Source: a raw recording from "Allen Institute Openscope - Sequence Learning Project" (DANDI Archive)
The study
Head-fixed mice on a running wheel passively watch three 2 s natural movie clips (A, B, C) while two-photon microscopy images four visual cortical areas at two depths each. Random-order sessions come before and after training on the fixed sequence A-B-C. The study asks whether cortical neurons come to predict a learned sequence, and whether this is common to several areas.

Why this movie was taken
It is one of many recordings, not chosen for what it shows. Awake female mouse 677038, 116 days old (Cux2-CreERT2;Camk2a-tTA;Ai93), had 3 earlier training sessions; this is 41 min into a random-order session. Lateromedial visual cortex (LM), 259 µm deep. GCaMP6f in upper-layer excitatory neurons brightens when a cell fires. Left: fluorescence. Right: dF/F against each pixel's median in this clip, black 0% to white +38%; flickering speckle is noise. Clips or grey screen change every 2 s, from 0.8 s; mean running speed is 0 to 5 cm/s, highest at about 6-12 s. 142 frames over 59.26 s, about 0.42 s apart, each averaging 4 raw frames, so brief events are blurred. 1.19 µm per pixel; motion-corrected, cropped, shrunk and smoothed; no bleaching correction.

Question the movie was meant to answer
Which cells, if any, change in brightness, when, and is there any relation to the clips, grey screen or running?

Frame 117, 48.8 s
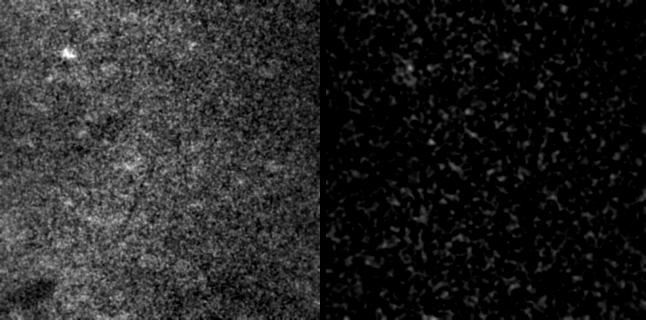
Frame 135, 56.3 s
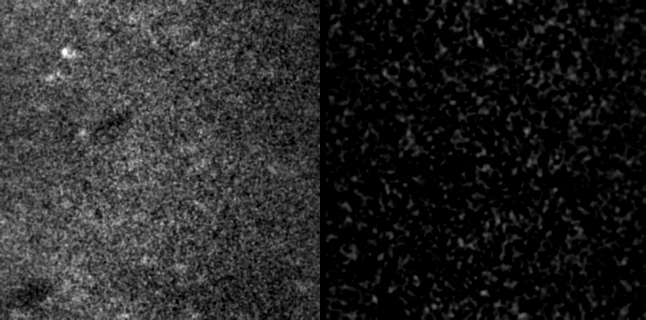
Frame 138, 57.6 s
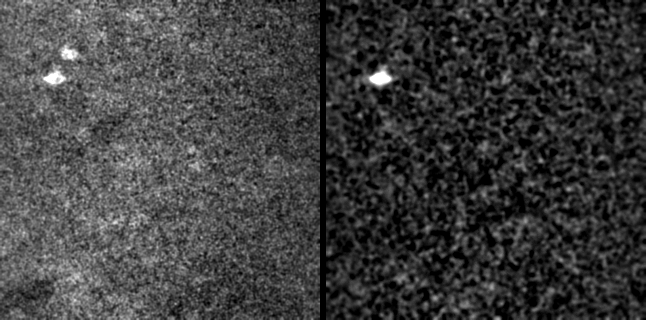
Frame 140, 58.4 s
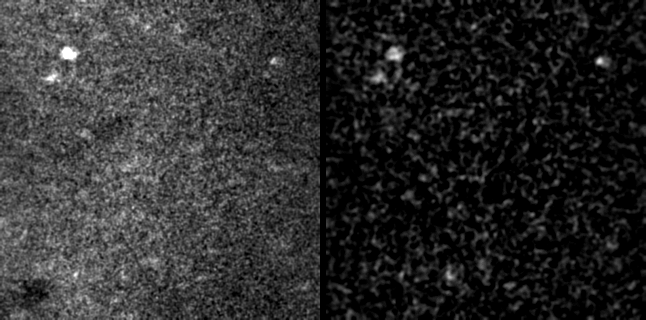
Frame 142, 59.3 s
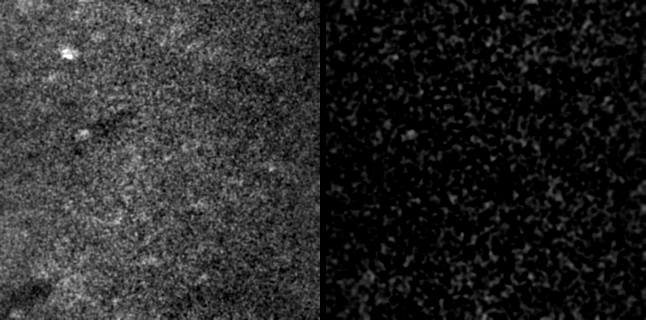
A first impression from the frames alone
The most clip-locked neuron goes from 9 of 10 preferred clips to 0 of 5 after about 42.8 s. Seen, from the notes' tally with the frames: among B and C clips that begin in view, it fires in those starting at 2.8, 4.8, 10.8, 12.8, 14.8, 20.8, 36.8, 38.8 and 40.8 s and misses only the one at 8.8 s. It then misses every one at 42.8, 46.8, 50.8, 52.8 and 56.8 s. The misses are therefore clustered in time, not scattered as trial-to-trial unreliability would predict. Other cells still burst strongly (off-centre at 44.6 s, strip-side at 50.9 s, bright cell's neighbour at 57.6 s), so sensitivity was not lost across the field. Inference: stimulus adaptation, falling arousal, slow excitability change, changed network drive or a small focal shift affecting this soma could cause it. The split point was chosen after looking.

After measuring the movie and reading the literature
One visual neuron's clip responses stop mid-minute
A mouse visual-cortex neuron that answered 9 of 11 showings of two short film clips answered none of the next five clearly; what is probably the same neuron made the opposite switch, for one of those clips, in a recording three days earlier.

The tests that would settle the cause, pupil, gaze and the full session trace of this cell, could not be run. What follows concerns 1 cell and 16 trials.

The neuron, in the mouse's lateromedial visual cortex, answers two of three film clips with precise timing: every strong brightening falls 0.4-1.4 s into clip C or 1.2-2.0 s into clip B. It answers 9 of the first 11 showings, the last at 42.4 s, then none of the next five clearly. The first reader's 9 of 10 omitted one clip whose response window is in view. Clip C still yields about a sixth of its earlier brightening, above all 14 control windows, so the response is strongly reduced rather than gone.

The clustering survives correction for a split chosen afterwards, but modestly (p 0.015-0.04). Clip C carries it; clip B alone does not.

The instrument is an unlikely cause. Position is steady, the resting soma is equally bright before and after, B and C events share one soma, and the field-wide response to C is unchanged. Averaging and display clipping cannot selectively remove the late events.

Three days earlier, the cell at the matching place ignores four B clips and then answers five of five. This opposite switch argues against adaptation or fatigue as a sufficient cause. It is not a clean repeat. There the cell answers none of five C clips, including one during its responsive period, and its delay to B is shorter. Another cell begins answering C at about the same time, and the field's spatial response pattern to B changes. These facts favour a shift of gaze or a shared state on that day. In the main movie the corresponding spatial pattern for C does not change, so gaze is unproven in both directions. Identity across days is inferred from registration. A third recording gave one strong event in 17 clips with an uncertain match.

Running is not sufficient: the cell is strong at 37-40 s with the mouse still. Yet other activity, including other C-responding cells, faded by about 18 s, so waning arousal may contribute. Across six movies clumped hits are no more common than in shifted traces, so no general rule is claimed.

The best account is ordinary slow variability in how strongly a cell is driven by a movie, cause untested, with gaze as the main rival. The nearest work opened, PMC8397750, already describes movie-locked episodes whose gain varies independently; PMC11839951 and PMC9481246 describe state-linked changes within sessions. What is left as new is only this example in LM. The record does not report it, and no source paper was found.

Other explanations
1. Gaze shift moving the receptive field over the clip (about 30%). For: explains different B latency and lost C preference between days; in the earlier movie a second cell starts answering C near the switch, and the spatial pattern of the field's B response differs before and after (r 0.07, random splits median 0.41, 5th percentile 0.09). Against, in the main movie: spatial pattern of the field's C response is not changed (r 0.68, random splits median 0.59). That pattern is only a weak proxy; no eye data.
2. Chance run (about 10%). For: p only 0.015-0.04; clumping across cells does not exceed shifted traces. Against: clean split in the earlier movie.
3. Arousal/running alone (about 7%). For: early running; most other activity fades by about 18 s, including C-responding cells. Against: this cell is strong at 37-40 s with running logged as 0, and still answers at 42 s.
4. Stimulus adaptation (about 2%). Against: the earlier movie turns ON after repeated B; C12.8 and C38.8 directly follow another C and are answered. It may add to the late C losses.
5. Focus, motion, bleaching (about 1%). Against: checks. Small axial drift is not directly measurable.

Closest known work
PMC8397750 (Xia et al. 2021, passages opened), the nearest: V1 movie responses are sparse episodes with stable timing and variable gain; high trial-to-trial variability within sessions is stated; the episode, not the neuron, is the unit of week-to-week change. Same: movie-locked episodes of variable gain, apparently different B episodes on two days. Differs: V1, weeks. Left as new: only the tens-of-seconds hit and miss runs of one LM cell, not seen in the passages read.
PMC11839951 (2025, passages opened): six mouse visual areas including LM; what drives neuronal variability switches within seconds during natural movies. Differs: Neuropixels, LFP states with about 1.5 s dwell.
PMC9481246 (2022, passages opened): slow pupil and running changes alter responses between movie repeats in a session; population level.
PMC8397766 (2021, passages opened): drift of movie responses across sessions, not within a minute.
PMC4534383 and PMC4077315, abstracts only: shared gain; slow single-neuron response fluctuations in vitro.

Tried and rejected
Two cells mistaken for one: footprints coincide. Clip labels swapped between days: field-mean time courses of A, B and C agree across same-mouse movies. ROI size: no effect. Focus, drift, bleaching: no step. Display clipping and duplicated frames: cannot cause the misses. Averaging 4 raw frames blurs brief events and could hide weak late ones, but hits were averaged identically. Motion correction was done upstream and could not be re-examined. Choice of the minute: one excerpt of a session over an hour long; whether the silence lasts is unknown. A general rule of clumped hits: not beyond shifted controls.

